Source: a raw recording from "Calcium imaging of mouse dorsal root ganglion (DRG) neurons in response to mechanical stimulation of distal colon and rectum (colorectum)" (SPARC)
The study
The authors keep mouse colorectum, spinal nerves and DRGs (T12 to S1) connected ex vivo in warm Krebs solution. They stimulate the colorectum mechanically (distension, mucosal shear) and then chemically, to characterize the sensitivity of its sensory neurons and where they lie among the ganglia.

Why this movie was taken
It is one of many recordings across mice, ganglia and stimuli, not chosen for what it shows. T13 ganglion, male, 8.8 weeks, saline group. The stimulus, inferred from the file name, is probably graded distension (15 to 60 mmHg); onset times are not recorded. VGLUT2 sensory neurons express GCaMP6f (brighter when calcium rises); only a small share of a ganglion's neurons serve the colon. Widefield. Top: fluorescence as deposited, reduced in size. Bottom: same field, aligned, showing each spot's rise over its baseline relative to its surroundings (black none, white 4%), lightly smoothed in space and time; whole-field changes are hidden, and focus shifts, movement or debris can light it up; rings or crescents are probably dust. 175 frames, about 0.2 s apart, 0 to about 35 s (timed from this mouse's other recordings); one frame in 20 kept, so brief events can be missed. Scale unknown.

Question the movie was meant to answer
Do any neurons in this ganglion change calcium during the recording, and if so where, when and for how long?

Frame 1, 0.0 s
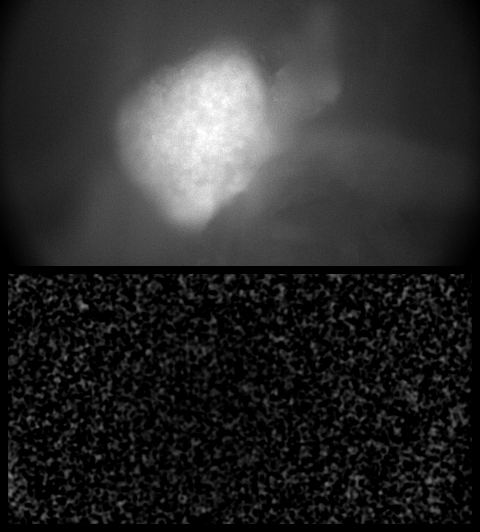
The T13 ganglion holds the cell bodies of sensory neurons, each with a single axon that splits, one branch running to peripheral tissue and the other to the spinal cord. When the colorectal wall is stretched, mechanically gated channels in the endings of colon-serving neurons depolarize them and spikes travel toward the cord. Spikes that invade the soma open voltage-gated calcium channels, and GCaMP6f brightens within a fraction of a second, then fades as calcium is pumped out or sequestered. Graded distension, the probable stimulus, would test which somata respond and at what pressure; other work suggests low- and high-threshold colonic afferents, and few cells here should serve the colon at all.

For now the neurons appear to be at rest. The ganglion glows with a mottled texture of packed, GCaMP-expressing somata, blurred by out-of-focus cells beneath, while the attached tissue, probably nerve or root, is much dimmer because it lacks dense cell bodies. This resting glow reflects indicator content as well as calcium, so a brighter soma is not necessarily an active one. In the change map, no soma-sized rise stands out within the ganglion; the faint spot beyond its margin lies off the neurons and is probably noise or debris.

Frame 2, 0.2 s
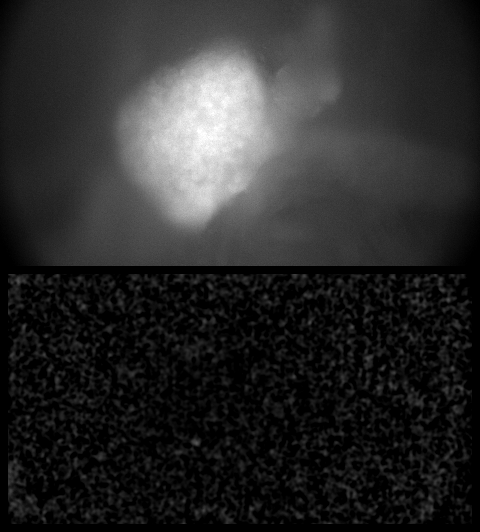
The ganglion as a whole still looks quiet, but one soma-sized spot in the part toward its tapered end is slightly brighter than its surroundings, by about 1%. Its fluorescence is already this high in the first frame, so no onset has been seen: the spot only becomes easier to tell from the background. The bright, densely packed ganglion gives less background flicker than the dim tissue around it, so a spot here deserves more attention than one outside.

If the signal is calcium, this neuron was already firing or recovering from firing when the recording began. A soma or fleck that bleaches faster than its neighbours, or a slow focus drift, would also look brightest at the start. A calcium transient should rise abruptly and decay over a second or two; a drift should simply slope. Its neighbours show no matching rise, and nothing yet links this cell to the colon. The spot outside the ganglion has weakened, which fits noise.

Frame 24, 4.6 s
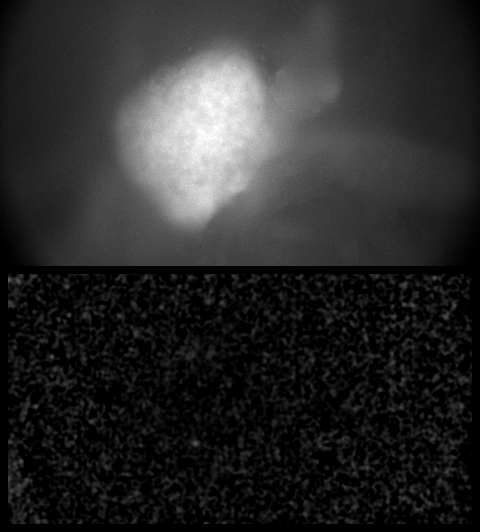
The spot toward the tapered end stays raised at about 1 to 1.3% over these four seconds, flickering but showing no distinct transient: it neither jumps up nor decays. Random noise now looks unlikely, because the same soma-sized spot persists throughout. In ganglia prepared the same way, one spike typically lifts somatic GCaMP6f by more than 3% and the signal is gone within 1 to 2 s (PMC6513768), so so small and level a signal does not look like discrete spikes in a focused cell. A cell with steadily raised calcium is possible, but a slow drift is at least as likely: in another recording of this ganglion the same spot dims steadily and never fires.

A hazier patch in the broad part of the ganglion is a little stronger at about 1.6 to 3.2 s, then weakens. It is wider than a soma and lacks a cell outline, so it could be deeper, defocused neurons, but tissue movement is at least as likely. The other neurons show no distinct rise. Without a known stimulus onset, neither signal can be tied to distension.

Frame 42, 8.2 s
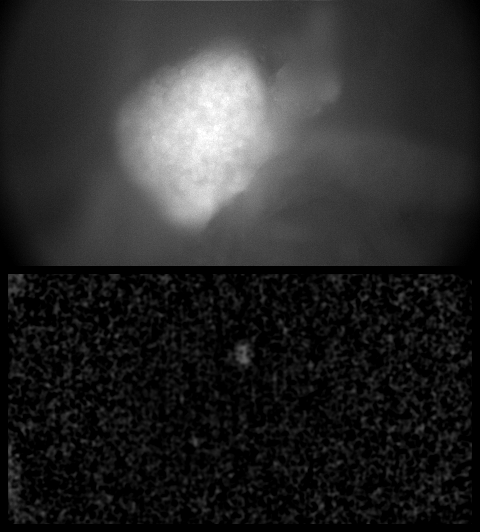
A second site, probably one neuron out of focus, takes up calcium in the broad part of the ganglion, near the margin facing the attached tissue. It begins to rise at about 6.4 s, is visible by 7.0 s and reaches roughly 1.5% over baseline by 7.6 to 8.2 s. A climb lasting more than a second suggests repeated spikes, each adding calcium before the last is cleared. The spot is broader, dimmer and less even than the one at the tapered end, as expected of a soma away from the focal plane; in a recording of this ganglion at another focal plane, a bright, compact soma lies at this same place, with a second soma just beside it that could also contribute. A tissue shift is unlikely, because the ganglion barely moves and the surrounding neurons show no matching change.

The spot toward the tapered end is still raised by a little under 1%, sloping slowly down without a transient, which fits drift better than firing. The hazier patch remains weak and indistinct. The new onset could reflect a pressure step reaching this cell's threshold, but without stimulus timing, spontaneous firing is equally possible.

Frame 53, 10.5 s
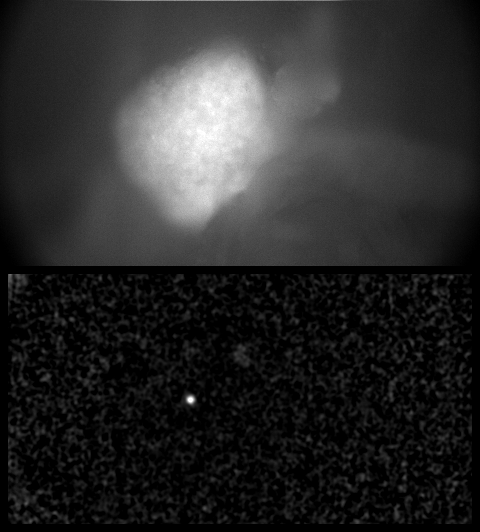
A third neuron, in the middle of the ganglion between the two earlier sites, abruptly takes up calcium. Its fluorescence is at baseline at 9.7 s, jumps by nearly 3% at about 9.9 s and again to about 5.5% at about 10.3 s, beyond the 4% top of the change map and the strongest rise so far. Each jump is complete within about 0.2 s, so spikes have invaded the soma at two separate moments about 0.4 s apart. In ganglia prepared the same way a single spike usually gives more than 3% (PMC6513768), so each step may be only one spike or a tight cluster, not a long burst. The sharp edge suggests a soma close to focus, and quiet neighbours argue against tissue movement. A drifting particle is still possible until the decay is seen.

The site near the attached tissue holds a plateau until about 9.5 s, then falls by about half within half a second. That fits a neuron that fired steadily for two to three seconds and then slowed. The tapered-end spot is faint at 10.5 s. The staggered timing could reflect different thresholds or independent spontaneous firing.

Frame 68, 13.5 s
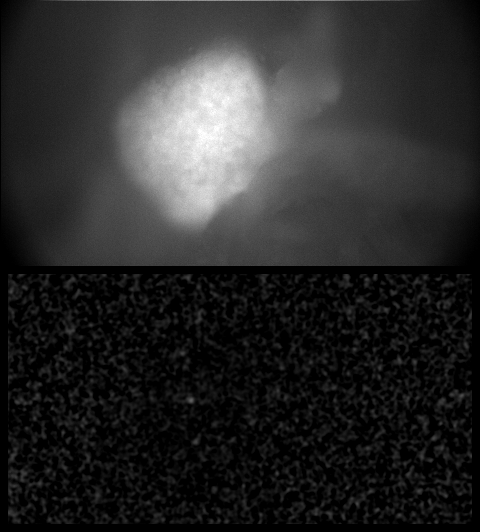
The middle neuron fires intermittently, at moments separated by quiet, rather than continuously. Its first calcium signal halves in about half a second and is close to baseline by 11.5 s. The same soma then jumps abruptly to about 5% at about 11.7 s and again to about 7% at about 12.3 s, halves in about 0.6 s and still holds about 1% at 13.5 s. With the two steps seen before, that makes four calcium entries in about 2.4 s, in two pairs. Repeated rises and decays in one fixed place make the drifting particle I left open unlikely. The falls show pumps, exchangers and mitochondria clearing calcium as soon as spikes stop, at about the pace of single-spike transients elsewhere, which return to baseline in 1 to 2 s (PMC6513768). Such sparse firing could come from a stretched ending or from spontaneous activity; stimulus timing would be needed to tell.

The site near the attached tissue had not finished: it strengthens slightly at 10.9 to 11.5 s, then fades to background by about 13 s. The tapered-end spot stays weakly raised and continues its slow decline, and the other neurons stay quiet, so activity remains confined to very few cells.

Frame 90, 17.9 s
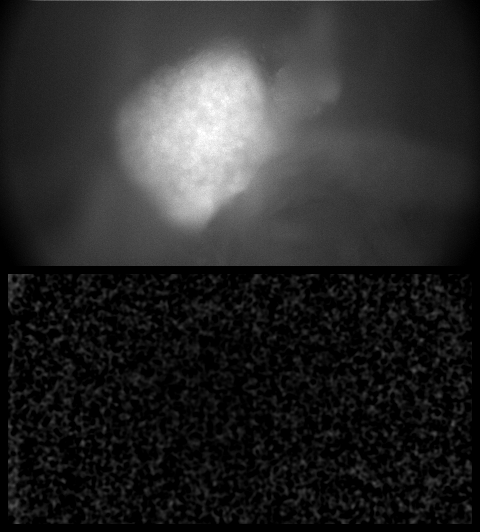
A fourth neuron, in the broad part of the ganglion on the side away from the attached tissue, takes up calcium as the middle neuron falls silent. Its compact, soma-sized spot is at most a trace at 13.5 s, then jumps by about 3% at 13.9 s, to about 4% at 14.5 s, and again to about 2.6% at 15.5 s and 16.3 to 16.5 s, decaying partly after each, and is gone by 17.9 s. Four abrupt rises 0.6 to 1.0 s apart look like low-rate firing, roughly one to two spikes or tight clusters per second, with calcium from each only partly cleared before the next. Tissue movement is unlikely, because its neighbours do not change with it.

The spacing differs from the middle neuron's, whose rises came in pairs 0.4 to 0.6 s apart with a gap of 1.4 s between them, so a shared rhythm such as colonic contractions is not apparent. Firing only a few spikes over seconds is typical of colorectal afferents near threshold (PMC6513768), but spontaneous firing could look the same.

The middle neuron's remnant fades to background by about 15 s, and no new transient appears at the other two sites. By 17.9 s every clear response so far has ended.

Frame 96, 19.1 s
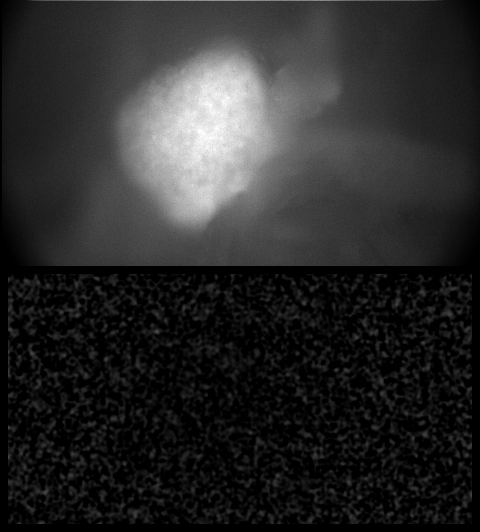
The ganglion is almost silent over this second, with at most one small, brief calcium rise. A hazy patch in the broad part of the ganglion, roughly midway between its two sides, is barely detectable at 18.1 s, clearest around 18.5 s at probably under 1% over baseline, and lost in the background by 19.1 s. One or a few spikes in a deeper, defocused neuron could give so weak a signal, but somatic transients in such ganglia usually take 1 to 2 s to fade (PMC6513768), longer than this. It is too weak and blurred to count as a fifth responder, or to assign to an earlier site. Slight tissue movement could also produce it, and time smoothing makes its persistence over several frames less convincing.

None of the four earlier sites shows a distinct new transient. The fourth cell, which had been firing at intervals of 1 s or less, has now been quiet for more than 2 s, so its firing has stopped rather than merely paused between spikes, although drive below spike threshold would go unseen.

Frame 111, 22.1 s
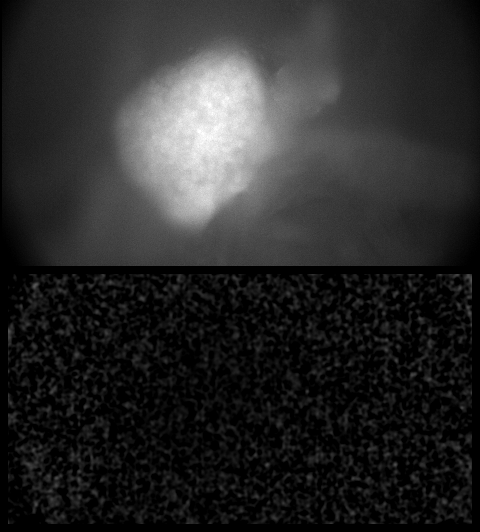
The ganglion's known responders stay silent for these three seconds, with no calcium rise at any of the four earlier sites, and the hazy patch seen near 18.5 s does not return. One small, compact rise of about 1% does appear at 20.5 to 20.9 s beside the margin facing the attached tissue, more than a soma's width outward from the site that was active earlier. It could be one spike in a defocused neuron, but the ganglion jolts slightly at that same moment, and movement of the bright margin is the likelier cause. It lasts well under a second and does not recur here. Faint brightening toward the field's edges lies off the neurons and is probably noise or a slight tissue shift.

With about four seconds now passed since the fourth neuron's signal cleared, the activity looks like an episode of staggered, low-rate firing, from about 7 to 17 s, rather than continuous firing. The endings may have adapted, the stimulus may have ended or paused, or spontaneous firing may simply have lapsed. Without stimulus timing these cannot be separated, and isolated spikes in defocused cells could still go undetected.

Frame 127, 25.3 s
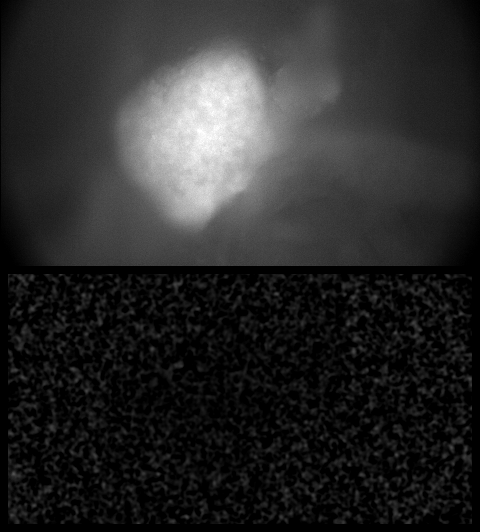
The ganglion's neurons remain silent for most of these three seconds, with no distinct transient at any of the four earlier sites. Their calcium has therefore stayed near baseline for about seven seconds since the last clear burst. Longer silence makes a brief pause between rhythmic bursts less likely and fits adapted endings, a stimulus that has ended or is holding steady, or a lapse in spontaneous firing.

Only at 25.3 s does a faint rise, well under 1% and irregular in outline, appear in the broad part of the ganglion on the side away from the attached tissue, the same general region as the fourth neuron. It could be the first calcium entry from a few spikes, but it is barely above the flicker and has no history in the preceding frames. Slight tissue movement continues and could also produce it. A real transient should strengthen there or decay in place.

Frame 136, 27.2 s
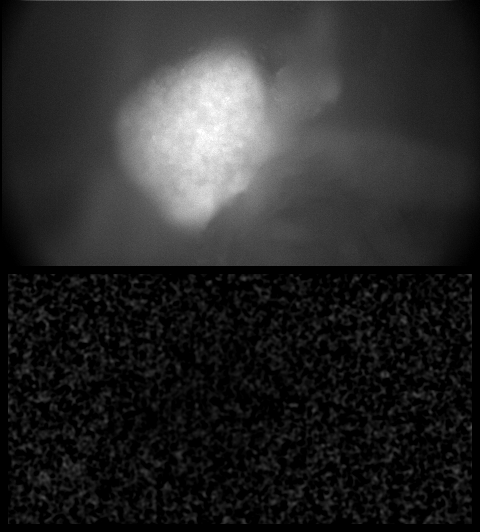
The ganglion's neurons stay silent over these two seconds, and the faint rise at 25.3 s on the side away from the attached tissue was probably not a calcium transient. It is already lost in the flicker by 25.7 s and neither strengthens nor decays in place afterward, as a soma clearing a burst's worth of calcium should; one or two spikes in a deep cell cannot be strictly excluded, but noise or the slight ongoing tissue shift explains it more simply.

None of the four earlier neurons shows a distinct rise, so about nine seconds have now passed since the last clear burst. The resting glow of the packed somata persists, so lost indicator signal is an unlikely reason for the quiet; the cells more probably are not firing enough to raise somatic calcium detectably. Whether their endings have adapted, the stimulus has ended or spontaneous firing has lapsed remains open.

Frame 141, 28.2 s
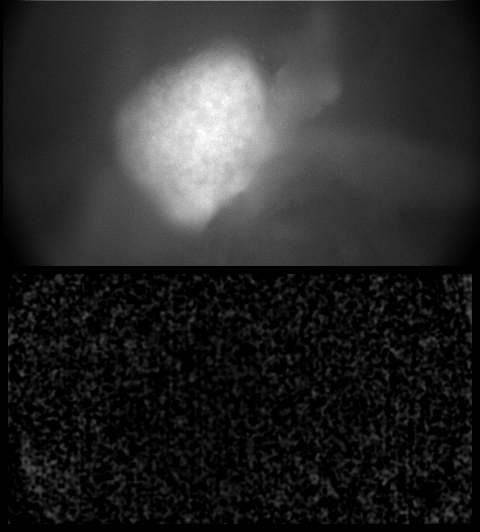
The ganglion's neurons remain silent over this second: no soma-sized calcium rise appears at any of the four earlier sites, and the packed somata flicker no more than before. The only change that builds is a broad, faint haze near the field's edge, well away from the ganglion. No bright, densely packed somata lie there, and it follows the border as the preparation shifts slightly, so it is probably a movement or illumination effect rather than calcium entry.

The quiet has now lasted about ten seconds, roughly as long as the main episode of bursts from about 7 to 17 s. All four cells are therefore probably below spike threshold, or firing too sparsely for GCaMP6f to report it, with somatic calcium held at rest by pumps and exchangers. This does not distinguish adapted endings from an ended stimulus or a lapse in spontaneous firing.

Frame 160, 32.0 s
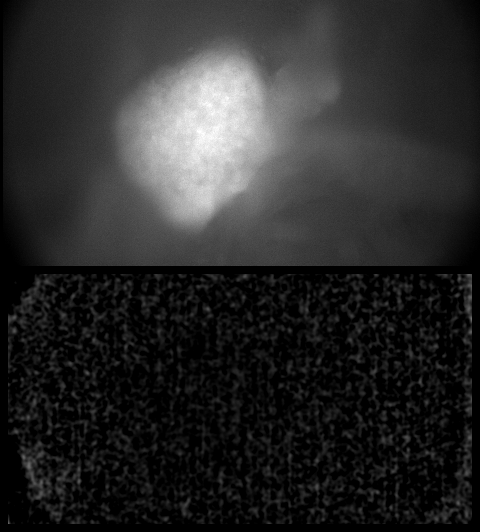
The ganglion's neurons stay silent for nearly four more seconds, with no soma-sized calcium rise at any of the four earlier sites or elsewhere among the packed somata. About 14 s have now passed since the last clear transient ended. The clear responses earlier went on for about four to six seconds each and reached roughly 1.5% in the blurred cell and 4 to 7% in the sharp ones, so anything similar should have stood out here. Even a single spike in a focused soma would probably show, since one usually gives more than 3% (PMC6513768); isolated spikes in deep or defocused cells could still be missed. The somata keep their resting glow, so the cells probably still hold working indicator and are simply not firing enough to load it with calcium.

The haze near the field's edge persists without the rise and decay of a calcium transient and hugs the border off the neurons, which supports the movement or illumination explanation. Adapted endings, an ended stimulus and lapsed spontaneous firing all remain possible.

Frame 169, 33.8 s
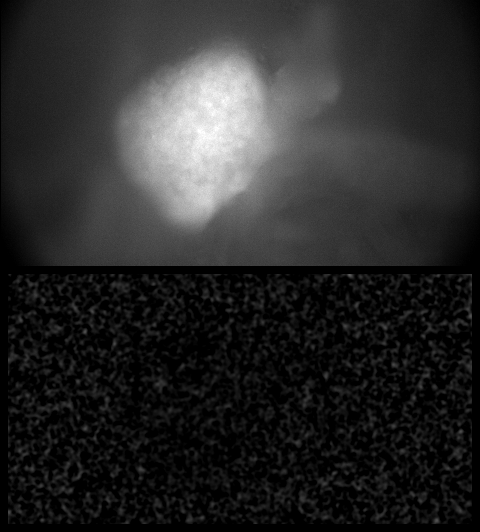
The ganglion's neurons remain silent for these nearly two seconds, with no distinct calcium rise at any of the four earlier sites. About 16 s have now passed since the last clear transient ended, while the somata keep their resting glow. A very faint patch in the broad part of the ganglion, on the side away from the attached tissue, is present only at 33.8 s and is no stronger than flicker that came to nothing before. It could be a few spikes in a deep cell, but does not count as renewed firing.

The haze near the field's edge holds steady through 33.4 s, then vanishes by 33.8 s as the field shifts. Cells clearing calcium would normally fade more gradually and would not depend on the field's position, so this strongly supports movement or uneven illumination rather than calcium entry. The cause of the neurons' quiet is still unresolved.

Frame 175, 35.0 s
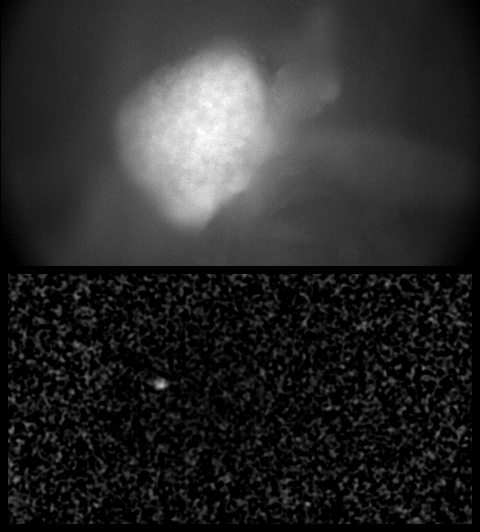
A neuron that had been silent all along, a fifth site, takes up calcium after about 16 s of quiet. It lies in the broad part of the ganglion on the side away from the attached tissue, several soma widths from the fourth neuron, which stays at baseline. Its soma-sized spot is clear by 34.0 s at about 1.2%, then steps up at about 34.6 s to nearly 3%, where it stays to 35.0 s. Two steps about 0.6 s apart suggest spikes invading the soma on at least two occasions, each admitting calcium before the last load is cleared. Neighbouring somata do not brighten with it, which argues against tissue movement. The faint patch I discounted at 33.8 s was at this place and was therefore probably this transient's onset, though time smoothing may have made it appear early.

In another recording of this ganglion, made during mucosal shear, this cell and the fourth light up together as two separate somata, so they are distinct neurons and both can be active when the colorectum is stimulated. A weaker spot nearby at 34.0 to 34.2 s fades by 34.4 s and is too slight to call a responder. The recording ends before any decay, so the response's duration is unknown, and a new pressure step or spontaneous firing could have triggered it.

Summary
Each sensory neuron in the T13 ganglion carries spikes from its peripheral ending past its soma toward the cord. Spikes that invade the soma open calcium channels, so GCaMP6f brightens, then fades as calcium is cleared. Nearly all of the packed somata stayed at rest. A site near the attached tissue, probably one defocused neuron, rose from about 6.4 s, held about 1.5% until 9.5 s and faded by about 13 s. A middle neuron jumped abruptly at about 9.9, 10.3, 11.7 and 12.3 s, reaching about 7%, and was back at baseline by about 15 s. A fourth site, a neuron on the side away from the attached tissue, jumped at 13.9, 14.5, 15.5 and about 16.4 s, reaching about 4%, and was quiet by 17.9 s. No clear transient followed for about 16 s. At 34.0 s a different neuron, several soma widths from the fourth, began to rise and was near 3% when the recording ended. A spot toward the tapered end declined steadily by about 2% over the whole recording without any transient, and is probably drift or bleaching rather than firing.

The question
Yes: a few neurons change calcium. Three are clear: the middle neuron (9.9 to about 14 s), the one on the side away from the attached tissue (13.9 to about 17.5 s) and the late one (34.0 to at least 35.0 s). The frames at 10.5, 12.5, 14.5 and 35.0 s show them best, with quiet neighbours. The site near the attached tissue (6.4 to about 13 s) is likely, though a second soma beside it could contribute. The tapered-end spot and a brief 1% rise at the margin near 20.7 s, which coincides with a tissue jolt, should not be counted. The late response is cut off, and skipped frames limit timing. Nothing here shows that distension caused any response.

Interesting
1. The middle and fourth neurons fired in discrete steps, four each, 0.4 to 1.4 s apart. In L5 to S1 ganglia prepared in a similar way one spike usually gives more than 3% and fades in 1 to 2 s (PMC6513768), so each step may be one spike or a tight cluster. The steps are fairly certain, the spike counts are not. Their spacings differ, so a shared contractile rhythm is not apparent, and that earlier preparation kept nifedipine in the Krebs, which would suppress contractions. Imaging every frame while recording nerve spikes would settle the counts.

2. The responders fired largely in turn, and the late one was new. In that earlier work pressure rose in 5 s steps and low-threshold afferents responded at every step; no cell here clearly repeats that way, although the stimulus may not have run through this whole recording. All four sites also become active in a mucosal-shear recording of this ganglion, and the fourth and the site near the attached tissue in another probable distension recording. They could be colonic afferents sensitive to both stimuli, or cells that fire spontaneously. Repeated, timed steps and no-stimulus controls would decide.

3. The middle neuron's signal halved in about half a second, while the site near the attached tissue held a plateau for 2 to 3 s. Sustained firing, slower clearance or blur from overlapping cells could explain the difference. The contrast is fairly certain, its cause unknown. Refocusing on that soma while evoking counted spikes by nerve stimulation would separate these.

